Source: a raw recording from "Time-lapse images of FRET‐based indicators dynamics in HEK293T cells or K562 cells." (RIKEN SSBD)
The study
Clustered protocadherins are cell-surface adhesion proteins involved in neuronal self-recognition. The authors test FRET indicators of their binding between cells. Two HEK293T populations, expressing mouse protocadherin γB2 with donor mTurquoise2 in EC1 or acceptor Venus in EC5, both lacking the intracellular domain, were mixed and imaged live 24 h later.

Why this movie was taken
It is one of several acceptor-photobleaching recordings comparing original with optimized linkers and matched with mismatched protocadherins; this is a matched pair with original linkers. Top, cyan: donor (405 nm excitation). Bottom, yellow: Venus excited directly at 515 nm, not a FRET channel. Both panels show the same 27.6 x 7.2 µm field. Single confocal plane, 60x; 60 frames, about 1.06 s apart, 0 to 62.5 s. Between frames 10 (9.5 s) and 11 (10.6 s), a full-power 515 nm pulse was aimed at an undrawn 2.8 µm circle, about 62% from the left and 40% from the top of each panel. Donor brightening there would indicate FRET. Lightly smoothed, enlarged 3x (0.046 µm per pixel), fixed contrast per channel, no drift or fading correction; the brightest donor pixels saturate.

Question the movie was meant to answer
Does donor signal in the targeted part of the contact change after the acceptor-bleaching pulse, and how do both channels behave there and elsewhere over time?

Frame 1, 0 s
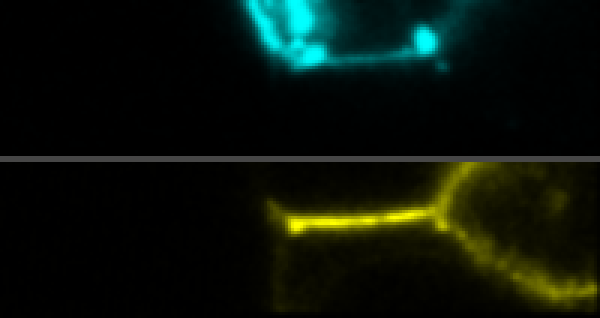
Two HEK293T populations meet here through matched protocadherin γB2. In other structural work, clustered protocadherins from opposing cells bind homophilically and antiparallel through EC1 to EC4, which should bring mTurquoise2 in EC1 of one molecule near Venus in EC5 of its partner. If they lie within a few nanometres, the donor passes energy to Venus and is dimmed. Destroying Venus in part of the contact will test this, because released donor should brighten there and not along the untreated remainder.

Before the pulse, the junction is already established. A donor cell presses a flat face, roughly 7 µm long, against a Venus cell below, and a second Venus cell adjoins one end. Venus is much denser along this interface than on the lower cell's faint free side, as expected if trans binding traps diffusing protocadherin, though this does not prove binding. Donor also lines the interface, but thinly; its brightest pools lie at the contact's ends and along or just inside the donor cell's flank, probably membrane folds or intracellular stores. Quenching by FRET could contribute to the weak donor line, but so could low donor abundance, and this frame cannot separate them. The saturated pools could not reveal further brightening.

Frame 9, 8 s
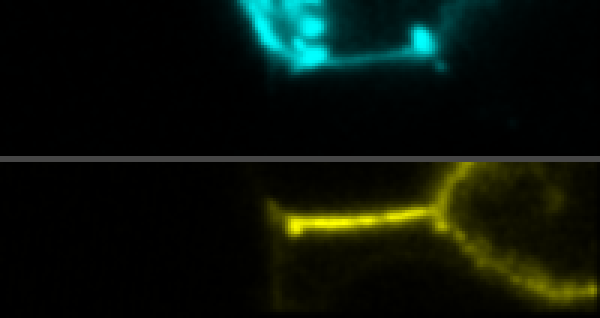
The junction holds steady over these last seconds before the pulse, giving a baseline for the test. Venus stays dense along the same contact and donor persists as a thin line, with no sustained rise or fall in either beyond a frame-to-frame flicker of about 3%. Neither the adhesion nor its protein content is visibly remodelling on this timescale, and routine imaging is not bleaching Venus enough to unmask donor.

The donor cell's bright pools are more restless. Inside its flank, a nearly continuous mass resolves from about 5 s into separate rounded bodies, and the pool at the far end of the contact changes outline slightly. Such rapid movement fits mobile vesicles or endosomes carrying protocadherin, though shifting membrane folds or slight focus change could look similar. That far-end pool lies about half a micrometre beyond the circle to be bleached, but its glow spreads onto the contact line, so its movement could mimic a donor response at that end; the middle of the thin contact line is the safer readout.

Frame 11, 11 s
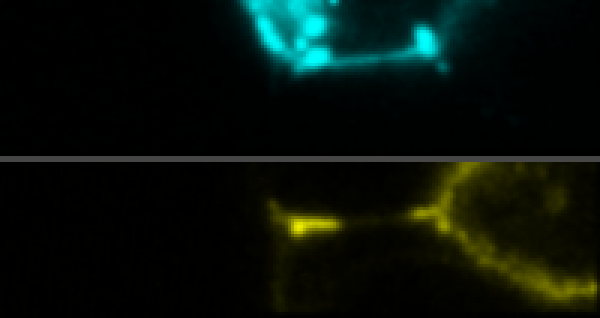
The pulse destroys most Venus in the targeted middle-to-far part of the junction between one frame and the next, and the donor line facing it brightens at once. Venus there falls by about 90%, opening a gap about 3 µm long, while donor still runs unbroken across it and its signal rises by about 14% over its earlier level, several times its frame-to-frame flicker. Immediate donor brightening exactly where the acceptor is lost is what release from FRET should look like, so some mTurquoise2 was probably within a few nanometres of Venus, as trans binding across the contact would place it. The gain is modest, so the linkers may hold the fluorophores far apart or poorly oriented, or only some donors are paired. Part of it could be an artefact: in other work, strong light at the yellow-protein wavelength alone brightened cyan proteins by 10 to 15% (PMC3072413).

The two ends of the Venus line stay lit but also dim, by roughly a fifth at the near end and two fifths at the far stub, because the bleaching light spills past its target. In the donor channel these ends lie mostly under the bright, near-saturated pools, so they offer no clean untreated comparison. The gap's edges are still fairly sharp, so unbleached Venus has not flooded in, though one frame is too early to judge its mobility.

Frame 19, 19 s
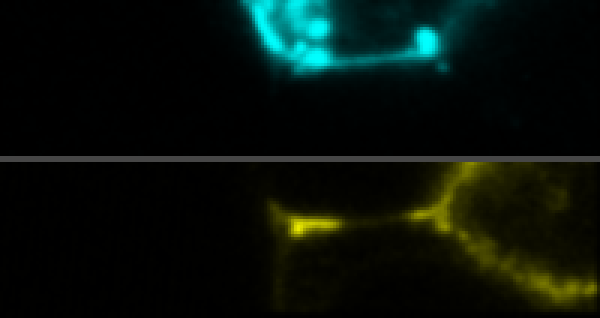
The unmasked donor stays bright and the bleached Venus is barely replaced about 8 s after the pulse. The donor line along the gap holds about 16% above its earlier level, so its gain is not a passing flicker; it fits FRET relief that lasts because few fresh acceptors reach the paired donors. Venus in the gap regains only a few per cent of what it lost, between the same two dimmed ends. Such slow exchange is not typical of a freely diffusing membrane protein: in other HEK293 contacts, LI-cadherin, which has no firm cytoplasmic anchor, diffuses at about 0.12 µm²/s even while trans-bound (PMC3478510), fast enough to begin refilling this gap. Most of this γB2 therefore seems held more firmly, by stable trans binding or lateral crowding. Tethering through the intracellular domain cannot explain it, because that domain is missing.

Meanwhile, a small donor-bearing body crosses the donor cell's interior, roughly parallel to the contact. It enters beside the flank at about 11 s, lingers from 12 to 14 s, then darts about 1.6 µm in the next two seconds, and is gone by 18 s, probably by leaving focus. This stop-and-go run at up to about 1 µm/s fits a vesicle carried by microtubule motors, supporting the idea that some donor is in intracellular traffic.

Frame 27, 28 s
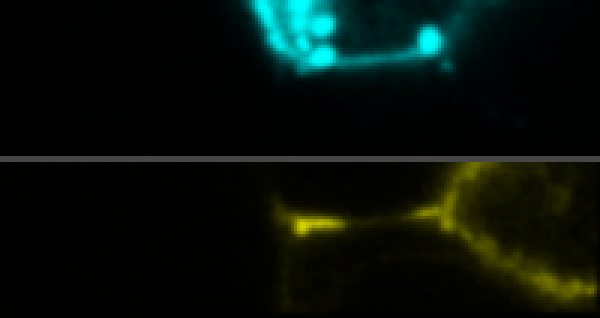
About 17 s after the pulse, the bleached γB2 still has not been replaced, and the donor facing it stays unmasked. The dark stretch of the Venus line is about as long as at 19 s, and the lit ends have neither closed in nor clearly spread into it. A protein diffusing at 0.1 µm²/s, modest for a free membrane protein, should have partly refilled the middle by now. Slow exchange within the contact therefore remains the best reading, although a bleached column above and below this plane would also limit supply. Both lit ends dim slightly, which fits mild imaging bleaching or focus change at least as well as protein loss.

Donor along the dark stretch remains continuous and holds its gain, about 17% above its level before the pulse. With no new Venus arriving to quench it, this is what lasting FRET relief predicts.

The whole junction slides by a little over 0.1 µm toward the second Venus cell, as cell movement or drift would produce. The donor pools at both ends become rounder, probably as vesicles or folds rearrange; their change does not report FRET.

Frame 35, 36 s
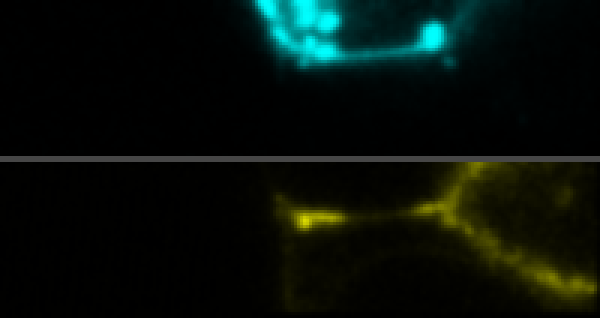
The bleached γB2 is still held in place: 25 s after the pulse, the dark stretch remains about 3 µm long. Its two lit ends have crept inward by no more than the blur of their edges, and the middle keeps only a faint trace of Venus. This extra time strengthens the case for slow exchange within the contact, though it still cannot separate trans binding from crowding or a limited supply of unbleached protein.

Donor along the dark stretch stays thin and continuous and keeps the brightness it gained at the pulse, neither growing nor fading. Fluorescence released from FRET should do this while its Venus partners stay bleached.

The contact moves about 0.25 µm toward the donor cell's interior, with both proteins travelling together. The adhesion therefore moves as a unit; the donor cell may be retracting slightly or its neighbour pushing, but drift is possible. The donor pool at the near end flattens and shrinks somewhat, while the far-end pool changes outline before rounding again, probably through vesicle or fold rearrangement.

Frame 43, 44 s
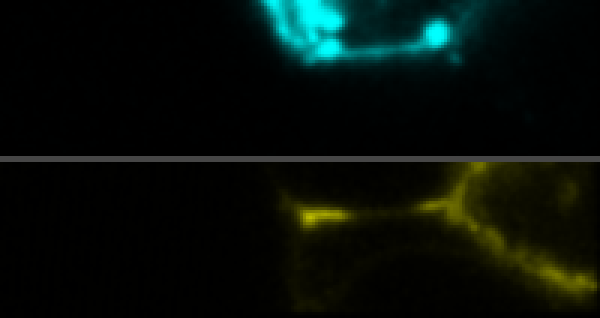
The bleached γB2 still has not exchanged 33 s after the pulse. The dark stretch of the Venus line remains about 3 µm long with only its faint residual trace, and its lit ends have not closed in. The brightest Venus spot at the near end fades slightly while the gap stays dark, which looks more like mild imaging bleaching or focus change than protein feeding the gap.

Donor stays continuous along the dark stretch and still holds its post-pulse gain of about 17%, with only brief local flicker, so FRET relief, if that is what it is, has not been undone by fresh acceptor.

The junction shifts about 0.2 to 0.3 µm toward the second Venus cell and slightly toward the donor cell's interior. The lower cell's free side and a spot inside the second Venus cell shift in a similar direction, so sample drift or movement of the whole group now seems likelier than the donor-cell retraction suggested at 36 s.

Inside the donor cell's flank, some rounded bodies crowd into a more continuous mass, probably vesicles or folds rearranging; saturation hides whether any fuse.

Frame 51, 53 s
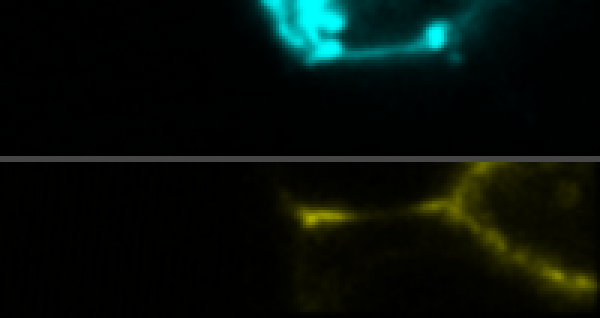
The bleached γB2 remains essentially unexchanged 42 s after the pulse. The dark stretch is still close to 3 µm long, and although the near lit end tapers a little further into it, this is no larger than frame-to-frame edge blur, and the middle keeps only a faint trace of Venus. The adhesion barely moves, so drift is not hiding recovery. Slow exchange remains the best reading, probably from trans binding or crowding, with limited unbleached supply still possible.

Donor runs unbroken along the dark stretch at nearly a fifth above its level before the pulse. The donor gain and the Venus loss therefore persist together, as expected if the donors there stay beside bleached partners.

The far-end donor pool stays rounded until 49 s, bulges toward the cell interior at 50 s and is narrower by 53 s, while the near-end pool flattens along the contact. Vesicles or membrane folds are probably rearranging there. A faint Venus arc inside the lower cell, perhaps an internal membrane, also fades, so a slight focus change may contribute.

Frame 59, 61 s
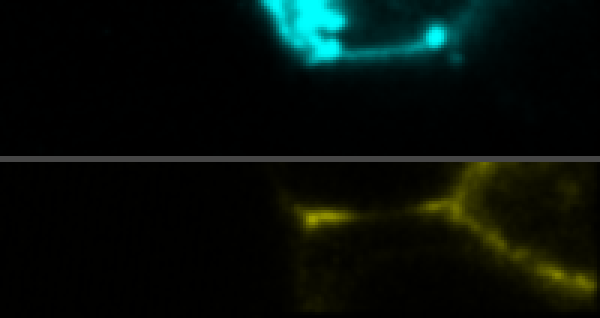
Some 51 s after the pulse, the bleached γB2 has still not been appreciably replaced: the gap in the Venus line keeps its length and only a faint residual trace, while the contact stays almost stationary. The near edge has blurred by only about 0.2 µm, so protein diffuses there at well under 0.01 µm²/s, too slowly for loose, rapidly exchanging trans bonds. In other HEK293 contacts, γB4 lacking its intracellular domain packs into ordered zigzag arrays (PMC11830823); similar packing could hold γB2 here, though limited unbleached supply and simple crowding remain possible.

Donor still runs continuously across the dark stretch and keeps a gain of about 18%. This matched pair with original linkers therefore gives a small but lasting donor response, consistent with weak FRET. Weak transfer does not argue against binding: bound partners could hold the fluorophores too far apart or poorly oriented.

The far-end donor pool narrows and then rounds up again by 61 s, continuing the likely vesicle or fold rearrangement. The spot inside the second Venus cell grows indistinct, probably by moving out of focus.

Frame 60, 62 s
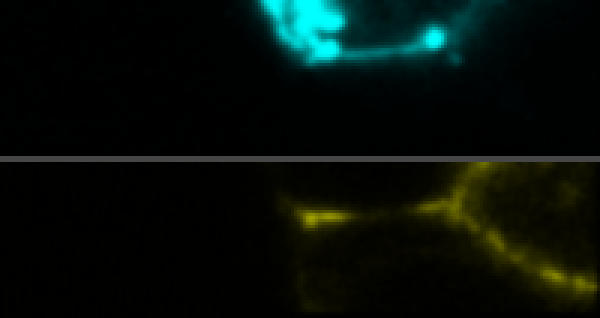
The system does not visibly change in this last second. The bleached stretch of the contact still lacks Venus about 52 s after the pulse, with its two lit ends in place, and donor still bridges it as a thin, unbroken line, brighter than before the pulse. The far-end donor pool shifts and rounds only within its earlier restlessness.

The recording thus ends with a lasting loss of Venus and a lasting, modest donor gain, about 16 to 18%, in the bleached stretch. The adhesion survives the pulse, and most of its γB2 on the Venus side stays put for nearly a minute without an intracellular domain, probably through trans binding, ordered packing or crowding. With the original linkers, some mTurquoise2 probably sits close enough to Venus for weak transfer, but the distance or orientation is poor, or few donors are paired. A mismatched pair given the same pulse would be needed to show how much of the gain is FRET and how much is a direct effect of the light on the donor.

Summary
Mouse γB2 protocadherins on opposing HEK293T cells probably bind in trans, concentrating Venus-tagged protein where the cells meet. If binding brings mTurquoise2 close enough to Venus, the donor is dimmed and should brighten once Venus is bleached.

From 0 to 9.5 s, the donor cell and lower Venus cell keep a stable contact about 7 µm long, with dense Venus and a thin donor line. By 10.6 s, the pulse has removed about 90% of Venus from about 3 µm of it, and the donor line there has brightened at once; over the following seconds it settles about 16% above its earlier level. Both changes last to 62 s. The gap keeps its length with only a faint trace of Venus, so most γB2 on this face is replaced slowly, probably because it is bound or crowded, although unbleached supply may be limited.

The whole contact drifts by under 1 µm. Donor pools rearrange throughout: the flank mass grows and the far-end pool shrinks late on, through traffic, folding or focus change. A small body crosses the donor cell's interior in a stop-and-go run between 11 and 17 s, probably vesicle traffic.

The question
Yes, donor changes in the targeted contact. It rises by about 14% in the first frame after the pulse and stays about 16 to 18% above baseline to the end, against frame-to-frame flicker of about 3%. If all of this is FRET relief, the apparent transfer efficiency is roughly 15%. The same analysis gives rises of 20 to 26% in three other original-linker recordings and about 50% in two with optimized linkers, so this response is real but weak. Some of it could be direct photoactivation of the donor, which reached 10 to 15% for other cyan proteins (PMC3072413); a mismatched pair or donor-only contact would settle that.

Venus in the target drops between 9.5 and 10.6 s and has not appreciably recovered by 62.5 s. Elsewhere, spill from the pulse dims the near end by about a fifth and the far stub by about two fifths. They lose a further third and a quarter by the end, while the second Venus cell's membrane loses about an eighth, as imaging bleaching or focus change would produce. Donor beside the target cannot be compared cleanly, because near-saturated pools cover both ends of the contact.

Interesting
1. Bleached γB2 is barely replaced for 52 s despite lacking its intracellular domain, with diffusion well under 0.01 µm²/s. Trans-bound LI-cadherin in HEK293 contacts moves at about 0.12 µm²/s (PMC3478510), so loose trans binding is not enough. Ordered packing, seen for γB4 lacking the same domain (PMC11830823), could hold it. Slow replacement is fairly certain, its cause is not. Bleaching equal lengths of contact and free membrane, and comparing trans-binding and cis-binding mutants, would test this.

2. A small donor spot persists from 0 to 62 s just beyond the far end, where the donor cell and both Venus cells meet, and travels with the junction. It could be a donor-cell protrusion wedged between neighbours, or donor membrane taken up by a Venus cell. Its presence is fairly certain, its identity a guess. Z-stacks with a separate donor-cell membrane dye, then electron microscopy, could decide.

3. Donor is far brighter in flank and end pools than on the contact. Much of it may sit in mobile endosomes, leaving few donors to pair. Confidence is moderate, since folds could look similar. Surface-only labelling and endosome markers would test this.

